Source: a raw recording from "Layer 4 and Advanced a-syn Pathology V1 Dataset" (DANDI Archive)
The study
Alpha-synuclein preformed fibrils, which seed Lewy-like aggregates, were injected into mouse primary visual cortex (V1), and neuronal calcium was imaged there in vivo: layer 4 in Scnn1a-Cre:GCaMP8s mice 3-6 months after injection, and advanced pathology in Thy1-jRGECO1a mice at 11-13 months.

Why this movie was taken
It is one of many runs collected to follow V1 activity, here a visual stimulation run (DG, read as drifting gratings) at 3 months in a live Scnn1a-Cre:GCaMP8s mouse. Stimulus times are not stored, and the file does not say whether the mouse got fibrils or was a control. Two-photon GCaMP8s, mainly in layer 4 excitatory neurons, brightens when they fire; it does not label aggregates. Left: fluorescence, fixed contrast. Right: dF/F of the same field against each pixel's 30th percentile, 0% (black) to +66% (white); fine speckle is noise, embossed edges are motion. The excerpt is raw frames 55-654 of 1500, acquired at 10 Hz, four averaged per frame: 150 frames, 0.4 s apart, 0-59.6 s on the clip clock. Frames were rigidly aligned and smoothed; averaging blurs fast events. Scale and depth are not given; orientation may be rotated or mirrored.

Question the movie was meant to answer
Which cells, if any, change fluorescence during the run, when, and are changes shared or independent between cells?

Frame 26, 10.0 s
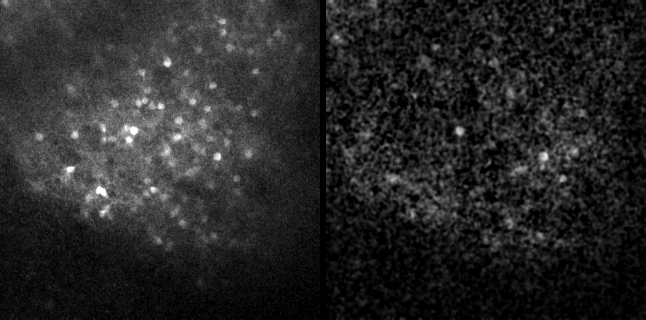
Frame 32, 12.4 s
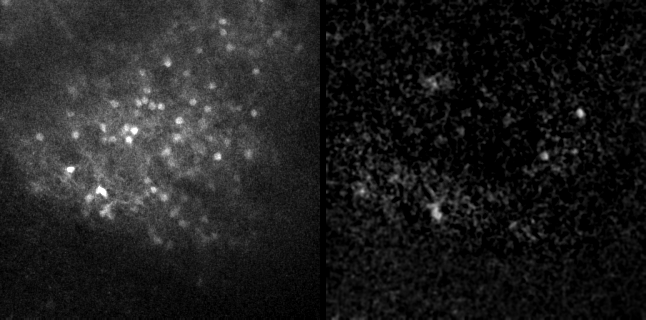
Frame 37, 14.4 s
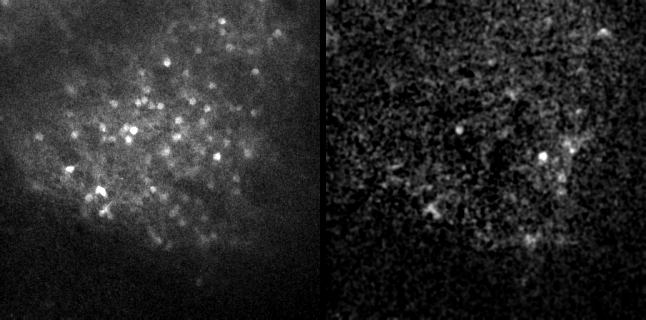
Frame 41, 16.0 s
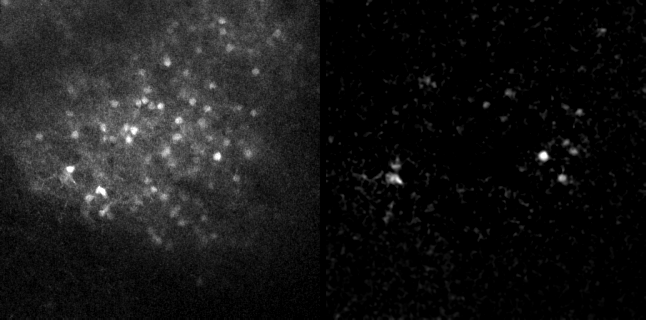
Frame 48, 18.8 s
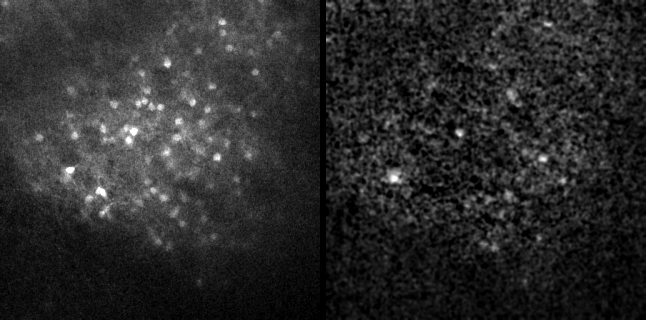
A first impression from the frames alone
Two neurons fire late in the same 4 s cycle but mainly in different parts of the minute. Taking the sudden diffuse drops (multiples of 4 s) as phase zero, the central-group soma is seen raised near 10.0, 14.4-14.8, 18.8, 22.8, 34.0, 50.8 and 54.4 s, roughly 2-2.8 s into the cycle. The upper-field soma peaks at 30.8, 38.8, 42.4 and 46.8 s, a similar phase, but also has a long bout from about 33.2 s. The first is mostly active before 23 s and after 50 s, the second between 30 and 49 s. A fast pacing signal combined with a slow gate deciding which cell follows it would fit; orientation-tuned cells in a blocked stimulus order would too (inference).

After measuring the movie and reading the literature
Two visual neurons share the stimulus beat
Two mouse visual-cortex neurons brighten at the same point of a four-second rhythm that fills the field in all five grating movies, most likely the stimulus clock, and their supposed turn-taking is no stronger than for a typical pair of cells.

Some decisive tests cannot be run: stimulus times, arousal and treatment are not stored, and only one minute is available. What can be tested supports the first half of the observation and not the second.

The two somata do share a phase. After annulus subtraction the central cell peaks at 2.15 s and the upper at 2.36 s of the 4 s cycle (p=0.016 and 0.027); in the left panel locking survives even strong subtraction (p<=0.010). It is modest: evoked rises are positive in 10 of 14 and 9 of 14 cycles, and the right-panel values would not survive correction for nine cells. Nor is it private to the pair: the surrounding annuli and whole field rise and fall together.

The clock is best identified between movies. All 5 of 5 grating runs, from four mice, have 4.0 s as their strongest period. Counted from the first raw frame, their phases agree (R=0.89, p=0.010), as expected of a stimulus started with acquisition. In the single spontaneous run the component is about a fifth as large and not significant (p=0.078), although its phase is not far from the others, so a weak acquisition-locked contribution is not excluded. Locked ROIs are 41-89% in grating runs and 1% of 145 there. That the clock is the grating trial is an inference.

The alternation largely reflects which peaks were noticed. The upper cell also fires at 3.2-6.4, 10.8, 14.0 and 18.0 s; the central cell fires at 34.0 and 46.8 s. Strong responses coincide in 4 of 14 cycles, against 2.5 expected. The pair's cycle correlation is -0.01, the 48th percentile of pairs of 101 ROIs, and its evoked correlation -0.06 (p=0.42). In the reader's favour, epoch means lean the stated way, the upper cell's contrast is the largest of 14 circular shifts (epoch chosen after the fact), and the central cell's level clusters in time (p=0.005).

Slow drift needs no stimulus: median persistence is 0.44 in the spontaneous run and 0.34 here, and about a third of pairs in both look opposed. Evoked amplitudes are not clustered, against blocked orientations; random-order tuning and ongoing drift remain unseparated, and the cause of the slow changes is untested.

These statements cover two cells and six one-minute excerpts. Nothing bears on alpha-synuclein. No source paper was found. The nearest opened work, PMC5519560, already shows coherent grating-driven neuropil around less reliable cells; nothing biological is left as new.

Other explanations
1) Orientation-tuned cells in a blocked order (about 8%). For: DG run, uneven amplitudes. Against: evoked-pattern lag correlations -0.17 to 0.02, evoked lag-1 median -0.08 with 6% of 101 ROIs at p<0.05, the chance rate. Random-order tuning stays open inside the leading account.
2) Slow gate deciding which cell follows (about 2-3%). For: epoch means and the upper cell's 1 of 14 rank. Against: pair correlations near zero; both cells respond together in 4 of 14 cycles, more than the 2.5 expected.
3) Neuropil supplies the whole shared phase (about 5%). For: same phase and stronger locking in the annuli. Against: locking survives annulus coefficient 1.2 at p<=0.010; somatic peaks exceed the annulus. Partial contribution is likely.
4) Screen light leak (about 2%). For: dark corners swing too, and the phase is locked to acquisition. Against: swing scales with brightness, 7.06 units in neuropil, 0.9-1.15 in dark corners, about 8-9% of each. A multiplicative laser or detector modulation would also scale, but should appear equally in the spontaneous run, where it is at most a fifth.
5) Lateral motion (<1%): a check. Axial motion is not measurable.
6) Processing: see tried_and_rejected.
Arousal and fibril effects: not testable.

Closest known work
Nearest: PMC5519560 (opened, passages), two-photon imaging of mouse V1 neuropil to drifting gratings. Same: neuropil responses more reliable than neighbouring cells and coherent across the field. Differs: layer 2/3, OGB and GCaMP6s, 0.5-0.6 s gratings with 1.5 s gaps, no fibrils. Left as new: nothing biological; only the recovery of a 4 s clock in these files.
PMC7092962 (opened, passages): about 90% of layer-4 cells respond to gratings, preferred response 28.9% dF/F. Same: layer-4 cells driven. Differs: known times, 6.5 s gratings with 13 s blanks; here only 41% of 101 ROIs lock in main.
PMC8643497 (opened, passages): striatal fibrils, S1 layer 2/3, more activity and synchrony at 9 months; cannot be linked, since treatment is unknown here.
PMC7728401 and PMC6510533 (abstract openings only, a check, not opened): slow ongoing activity added to evoked responses; details not checked.

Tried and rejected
Projection, averaging, excerpting: a single plane, so no projection. Averaging 4 frames could fold a 2.25 or 2.75 Hz raw rhythm (such as breathing) to 4 s; I cannot test this at 10 Hz, but a body rhythm should not hold one phase relative to acquisition start in 5 of 5 recordings from four mice. Excerpting cannot create the rhythm, since phase agrees after correcting for start frame, but a 60 s excerpt can create apparent alternation: slow drift plus 14-15 trials makes about a third of ROI pairs correlate below -0.2 (32% in main, 34% in spontaneous). The fixed 30th-percentile baseline hides dips.
Rejected or failed: left-panel amplitudes of the central soma (34% clipped); a responsive-cells-only comparison (1 ROI passed, script error), replaced by all pairs; re-finding cells in other movies; recurrence of trial patterns at 8 or 12 trials. My first draft said the spontaneous run had no 4 s peak; corrected to a small, non-significant one.

